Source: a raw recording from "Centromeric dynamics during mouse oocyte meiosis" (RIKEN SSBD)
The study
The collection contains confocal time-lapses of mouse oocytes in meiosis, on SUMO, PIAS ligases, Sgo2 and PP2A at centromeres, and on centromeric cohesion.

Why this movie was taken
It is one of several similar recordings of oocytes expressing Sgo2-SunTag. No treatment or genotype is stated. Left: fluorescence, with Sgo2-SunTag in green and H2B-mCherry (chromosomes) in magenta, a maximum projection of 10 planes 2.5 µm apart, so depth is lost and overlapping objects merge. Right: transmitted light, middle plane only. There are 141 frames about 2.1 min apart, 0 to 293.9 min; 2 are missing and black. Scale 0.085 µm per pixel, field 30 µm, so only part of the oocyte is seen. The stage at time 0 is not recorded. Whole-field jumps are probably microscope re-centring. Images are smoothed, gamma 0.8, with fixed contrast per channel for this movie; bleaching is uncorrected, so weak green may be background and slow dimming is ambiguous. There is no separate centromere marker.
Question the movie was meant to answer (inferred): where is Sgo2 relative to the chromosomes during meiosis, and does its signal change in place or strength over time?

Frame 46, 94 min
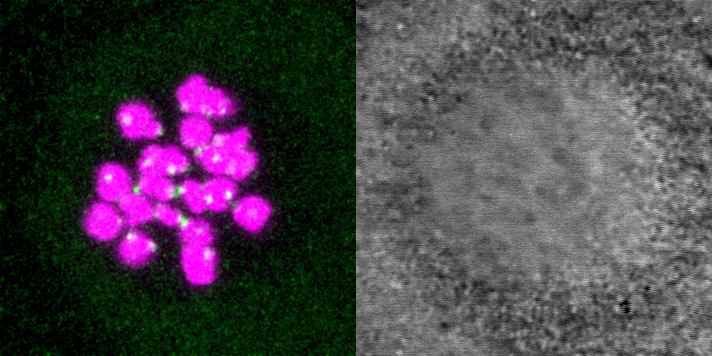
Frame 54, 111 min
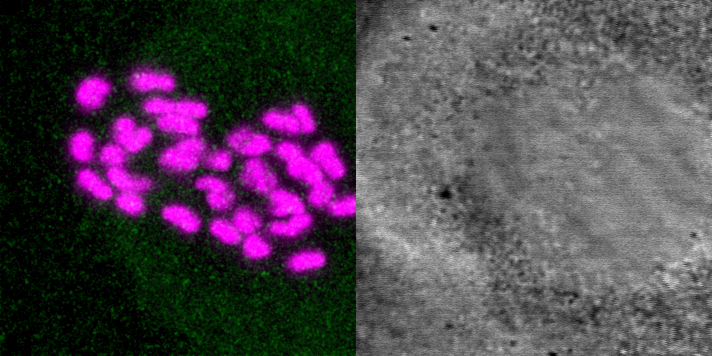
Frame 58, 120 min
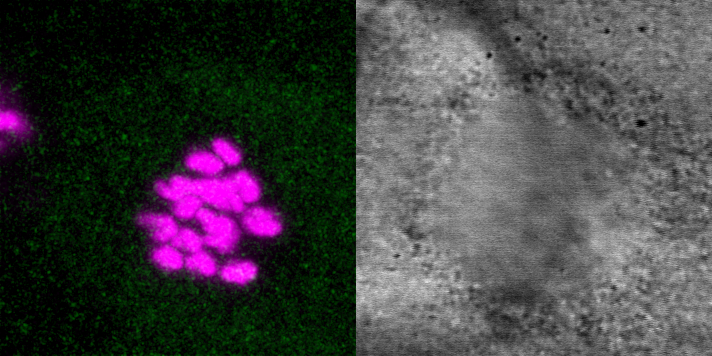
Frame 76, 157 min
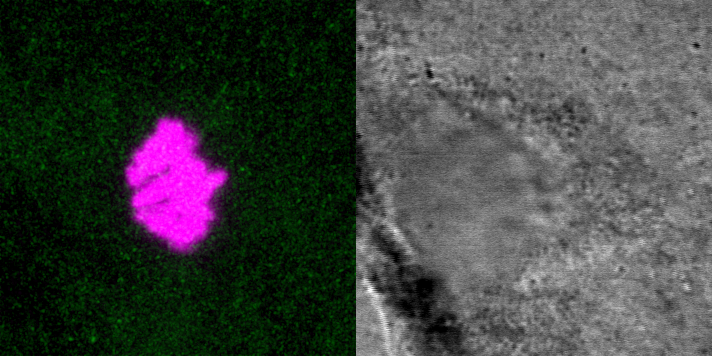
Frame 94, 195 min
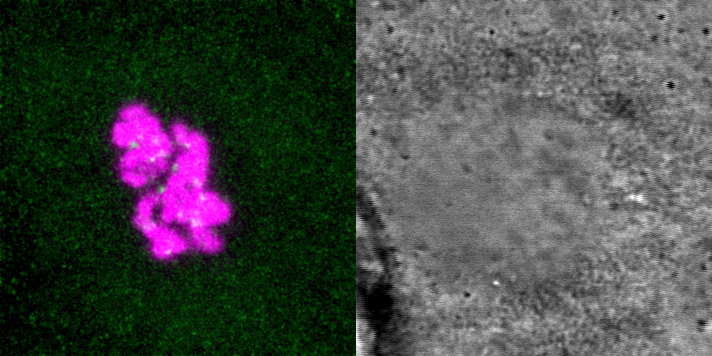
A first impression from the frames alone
Sgo2 foci vanish within minutes of bivalent splitting, stay undetectable for about 70 min, then return before meiosis II alignment. Frames: foci persist at 105 min when the bivalents have just split, are few and faint at 109 min, indistinct at 111 min, barely visible at 183 min and numerous by 195 min. Loss over about three frames followed by recovery cannot be bleaching, and sharply resolved chromosomes at 118-126 min have no foci. Established knowledge: sisters must stay joined through this interval, and shugoshin-PP2A is the classical protector. Inference: either Sgo2 remains below detection, or cohesion then depends on something else, such as separase being held inactive or a SUMO-dependent pathway.

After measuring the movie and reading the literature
Cohesion protector Sgo2 leaves centromeres between meiotic divisions
In 4 of 4 filmed mouse egg cells, spots of Sgo2, a protein that shields the glue between sister chromatids, faded as the first division began, and in the 2 whose egg chromosomes could be followed clearly they stayed too faint to see for about 70 minutes and then returned, almost certainly the behaviour these movies were published to show.

What could not be tested comes first: the source paper could not be opened, raw stacks and a centromere marker were not available, and nothing here reports on kinases, separase, SUMO or Rec8.

Sister chromatids must stay joined at centromeres after homologous chromosomes part. Sgo2, with the phosphatase PP2A, shields centromeric cohesin from separase. The first reader saw Sgo2 spots vanish at the split, stay absent about 70 min, and come back.

The pixels agree. Loss occurs in 4 of 4 movies. In L4 the signal goes from 0.73 of metaphase at the visible split to 0.48, 0.13 and 0.05 within three frames, while H2B stays sharp. Spots are missing on well-resolved chromosomes before these pack together. The signal stays at or below a tenth until frame 91, about 76 min, and returns to near metaphase level by frame 105, before alignment. L1 repeats the gap (about 70 min) on the oocyte's own set. L7 repeats it (about 74 min) on a set probably in the polar body. L16 is too noisy to test the gap.

How empty is the gap? In a strict test, real metaphase foci were scaled and combined by maximum into gap frames. In L4, 93-100% were found at full strength, 57-77% at half, 27-49% at 30%, and few at 20%. L1 and L7 do worse, and L16 sets no bound. So the claim is "below half, probably below about 30%", not "absent". The projection can hide weak foci; it could not hide metaphase-level foci in L4.

The best explanation is normal cycling: Sgo2 leaves as the metaphase state ends and rebinds on entry into meiosis II. That Bub1 and Mps1 activity localises Sgo2 in meiosis I is published; applying it to the gap is inference. Release and degradation cannot be separated: signal around the chromosomes dips at or after the split in L4, L7 and L16, with changing geometry and unbound probe.

Little is new. Endogenous SGOL2 disappears and is reloaded in mouse spermatocytes. A 2025 oocyte paper says cohesin at this transition may rest on undetectably low Sgo2 and/or the SUMO pathway, citing Ding et al 2018, and that cyclin B1-dependent inhibition of separase is then essential. Ding et al is almost certainly the source; that it shows this gap is inferred from its title, the file name and the citing text. The reader's proposed answers are the published ones, and these movies do not choose between them.

A decline before visible separation is convincing only in L7 (3.3-3.5 SD), noisy in L16, and within baseline range in L4. The weaker polar-body return (about 28 v 83 units in L4) may be optical or a matter of tag supply.

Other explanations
1. Residual Sgo2 below detection: not excluded; 20% strength is invisible and 30% marginal in L4, unresolved in L1 and L7. About 0.5 that some remains; compatible with the best explanation.
2. Dense telophase chromatin or projection hides foci: about 0.06. Against: foci are gone on resolved separate chromosomes at frames 54-58 and full-strength real foci are recovered 93-100% of the time in L4 gap frames. For: recovery at half strength is only 57-77%.
3. Bleaching, focus or display scaling: about 0.02. Against: return, fixed contrast, H2B edge unchanged.
4. Proteolysis then resynthesis instead of release: about 0.3. The ring signal dips at or after the split in three movies, but geometry changes and unbound SunTag probe make it uninterpretable.
5. Behaviour of the SunTag fusion only: about 0.05. Against: endogenous SGOL2 is likewise undetectable in early interkinesis in mouse spermatocytes (PMC2652116).

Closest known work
Nearest opened: PMC12436617 (passages), mouse oocytes. Same: Sgo2 possibly undetectable at the meiosis I-II transition, SUMO pathway as an alternative (citing Ding 2018), and cyclin B1-dependent separase inhibition essential after meiosis I. Differs: no live Sgo2 time course in the passages read.
PMC2652116 (opened in passages): fixed mouse spermatocytes; endogenous SGOL2 disappears at telophase I/early interkinesis and is reloaded in interkinesis. Same: loss and reloading. Differs: male, fixed, later loss than here.
Left as new relative to what I could open: only the minutes-scale timing in live oocytes, which the unread source probably shows.
PMC8013787 (opened in passages): Sgol2 at metaphase II, persisting around kinetochores at anaphase II onset; meiosis II only.
PMC5612927 (opened in passages): Mps1 and Bub1 kinase activity localise Sgo2 in meiosis I; no gap in what I read.
PMC7617652 (opened in passages): human SGO2 at metaphase I and II; no gap in what I read.
PMC8629431, PMC7072534 (opened in passages): no text on the gap found.
PMC3816256, PMC12017502, PMC5457479: not opened, abstract openings only.

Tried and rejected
Early decline as a finding: not kept, because L4 stays within its own baseline range. "Almost all half-strength foci would be found": withdrawn, stricter test gives 57-77% in L4 and 41-65% in L1 and L7. "Cytoplasm does not dim": withdrawn, the ring dips at or after the split in L4, L7 and L16. Diffuse transfer to chromatin: chromatin green is not above the ring in most L4 gap frames, about equal in L7. L16 as an independent gap: too noisy. L7's weak return as an oocyte measurement: the tracked cell is probably the polar body. Late L4 counts (about 60 foci) include the polar-body set and were not used as recovery.

